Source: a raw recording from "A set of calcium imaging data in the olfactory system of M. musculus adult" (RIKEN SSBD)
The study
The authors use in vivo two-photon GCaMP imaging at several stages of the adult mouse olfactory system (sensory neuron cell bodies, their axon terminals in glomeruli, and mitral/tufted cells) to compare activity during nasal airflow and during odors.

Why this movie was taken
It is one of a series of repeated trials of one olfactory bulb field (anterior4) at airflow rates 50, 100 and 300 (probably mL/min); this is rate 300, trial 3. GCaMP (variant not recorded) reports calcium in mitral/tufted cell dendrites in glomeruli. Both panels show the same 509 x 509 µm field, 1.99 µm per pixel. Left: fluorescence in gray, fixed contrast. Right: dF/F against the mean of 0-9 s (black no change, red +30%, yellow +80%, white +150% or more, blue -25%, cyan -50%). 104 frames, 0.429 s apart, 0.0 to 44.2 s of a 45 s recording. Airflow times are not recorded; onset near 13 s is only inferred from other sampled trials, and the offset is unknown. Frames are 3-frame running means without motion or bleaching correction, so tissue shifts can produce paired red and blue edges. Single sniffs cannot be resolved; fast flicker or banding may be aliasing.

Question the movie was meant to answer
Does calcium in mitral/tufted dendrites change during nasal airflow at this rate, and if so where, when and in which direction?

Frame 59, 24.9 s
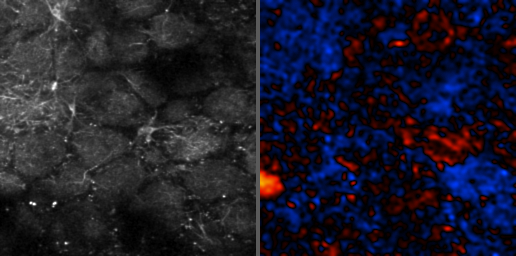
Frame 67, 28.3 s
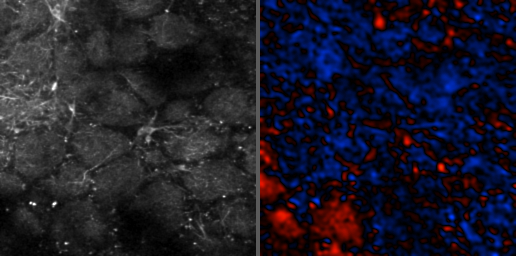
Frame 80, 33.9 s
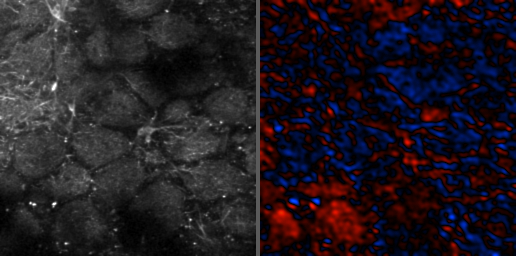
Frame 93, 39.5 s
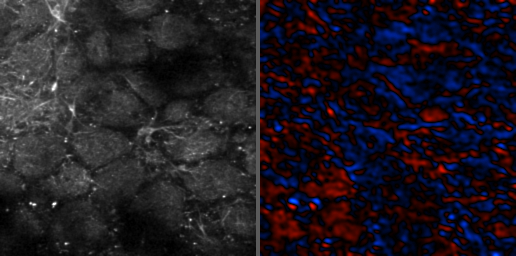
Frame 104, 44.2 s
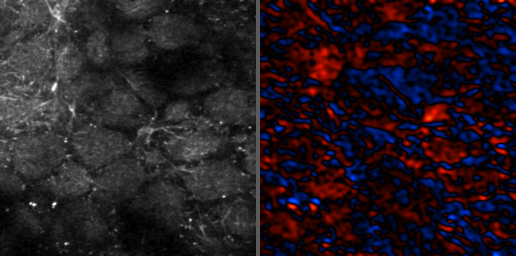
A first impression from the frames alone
Long after-response in glomeruli suppressed during airflow. These glomeruli fall about 10% during airflow, cross baseline near 25.3 s and remain raised for well over 10 s, while most of the excited network returns to or just below baseline. Earlier notes report the same rise in the other trials at this rate, and a smaller one at rate 50 near the same time although excitation had ended earlier. That favours a true airflow-off response. The duration is long for simple rebound firing, so sustained sensory input, lasting disinhibition or neuromodulation are candidates.

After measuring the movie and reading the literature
Two glomeruli overshoot when airflow probably stops
Two neighbouring glomeruli in a mouse olfactory bulb dim while air is probably flowing through the nose and then, in all three strong-airflow trials examined, become clearly brighter than before for about ten seconds.

Whether this rise follows the end of airflow cannot be tested here: valve times are missing and airflow duration is not seen to vary. The rise itself is solid in two glomeruli.

Most of the field lights up when airflow begins. Glomeruli A and B at the lower left instead dip, after a brief early rise, to about 27% below baseline in the main movie. They begin to climb near 24.5-24.9 s, peak 30-35% above baseline at 31.7 s, and lose half of that by 36-38 s. All three rate-300 trials show it. A scan that did not choose the place in advance found 33 patches overshooting in all three, all on A or B, while about half to two-thirds of suppressed patches did not overshoot. This is a property of two glomeruli, not of suppression in general.

The main movie drifts and its focus changes somewhat, but two steadier trials show larger overshoots. The signal survives two background subtractions. Smoothing over three frames cannot create a rise this long.

At low rates the picture is mixed. Excitation in view has nearly gone by 19 s, with at most 1.6% of pixels still raised, yet A steps up late in three of three trials, steepest at 24.45 s. That weakens release from lateral inhibition by this network. But A truly overshoots in only two of these three, B clearly in one, and B otherwise recovers early. In the rate-100 trial A is hardly suppressed against 0-9 s and still overshoots most. In one rate-50 trial it is strongly suppressed and barely overshoots. Depth of suppression therefore does not predict the overshoot.

An edge glomerulus keeps a small plateau until about 24 s in the rate-100 trial, as if air were still flowing. The same marker shows no clear step in either rate-50 trial, and A begins to ramp before 24 s in the rate-100 trial. Since excitation starts in the same frame in all six movies, a fixed delay after airflow onset fits as well. I still favour offset, because at rate 300 the rise coincides with the collapse of sustained excitation in three of three trials, but at about 65%.

Why these two glomeruli overshoot is untested. Returning sensory drive is plausible, since mitral/tufted suppression is mostly linked to reduced glutamate input. OFF glomeruli and rebound after odor inhibition are known, with duration tests that are lacking here. What remains new is the airflow stimulus, the mitral/tufted dendrites and the length, in one field and presumably one animal. The likely source paper was unreadable. Varying airflow duration with recorded valve times would decide it.

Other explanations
1. Fixed-delay event or slow recovery from the onset burst (about 20%). For: same onset and similar step time in all six movies; early ramp in 100 trial 2; edge marker absent in 2 of 2 rate-50 trials. Against: abrupt step, coincident with network collapse in 3 of 3 rate-300 trials.
2. Rebound that scales with depth of suppression. For: A and B are suppressed first at rate 300; depth and later rise correlate in the main movie (-0.63). Against: correlation is weak in the other two (-0.29, -0.10); 47-67% of suppressed patches at rate 300 do not overshoot; D, suppressed 12-22%, ends at -10 to +3%; A overshoots least in 50 trial 4, where suppressed about 30%, and most in 100 trial 2, where hardly suppressed. Cell-intrinsic rebound peculiar to A and B is not excluded.
3. Release from lateral inhibition by the excited network in view. For: timing at rate 300. Against: at rates 50 and 100 that network ends about 6 s before A steps. Inhibition from outside the view is untested.
4. Motion, focus, blood or halo (about 5-10%). Drift and focus change are real in the main movie but small in trials 1 and 4, where the overshoot is larger. Blood effects are untested; glomerular outlines and size speak against them.
5. Spontaneous slow activity (about 5%). Explains C, with its own late bursts, and perhaps part of the variable low-rate size, but not A and B at rate 300.
6. Changed breathing or arousal after airflow: untested; would have to be glomerulus-selective.

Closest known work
Nearest, opened: PMC3578271, in vivo imaging in mouse bulb. OFF responses in 3% of juxtaglomerular cells and 2% of responding glomerular regions; OFF cells shown to follow offset with three odor durations; rebound firing above prestimulus level in 4 of 7 odor-inhibited neurons. Same: inhibition then rise beyond baseline, glomerular OFF signals. Different, hence left as new: airflow instead of odor pulses of typically 2 s, M/T dendrites, overshoot lasting about 10 s or more at rate 300. Offset locking is tested there and not here.
PMC8059884 (opened): suppressive M/T calcium responses nearly always accompany reduced glutamate; the passages read describe no overshoot.
PMC13116878 (opened): stable glomerulus-specific basal activity driven by sensory neurons, airflow and acetylcholine; no airflow-off overshoot in passages read.
PMC3610170 (opened): sniff bursts at odor offset can produce apparent offset responses in awake mice.
PMC12506969 (opened): airflow discrimination; no such M/T overshoot in passages read.
PMC7335155 (opened): antagonism in sensory neurons; no offset overshoot in passages read.
PMC4219419 (opened): no passage matched offset or rebound.
PMC6596515, on airflow patterns in the bulb, could not be opened.

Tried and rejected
Generic rebound of all suppressed glomeruli: rejected by scan and by D. C as a third responder: not counted; its rise overlaps its own bursts, and no C patch passes in all three 300 trials. Motion or focus as full cause: rejected with trials 1 and 4. Edge glomerulus as a general airflow marker: works in 100 trial 2, fails in 2 of 2 rate-50 trials. Uniform response in all six movies: rejected. Comparing sizes across rates: unsafe, because the 50 and 100 movies are shifted about 4 px and differ in focus, and detector offset is unknown. Fixed delay versus offset: undecided.
Data processing: the 3-frame running mean blurs timing by about 0.4 s and can neither create a rise of about 10 s nor explain a 2 s spread of A onsets; the 0-9 s baseline cannot create a return above the 7-12.5 s level, which was checked; dF/F inflates percentages in dim areas, but the absolute rise is also positive. Display rounding and unsubtracted offset affect size, not sign. The 45 s excerpt cuts off the decay.

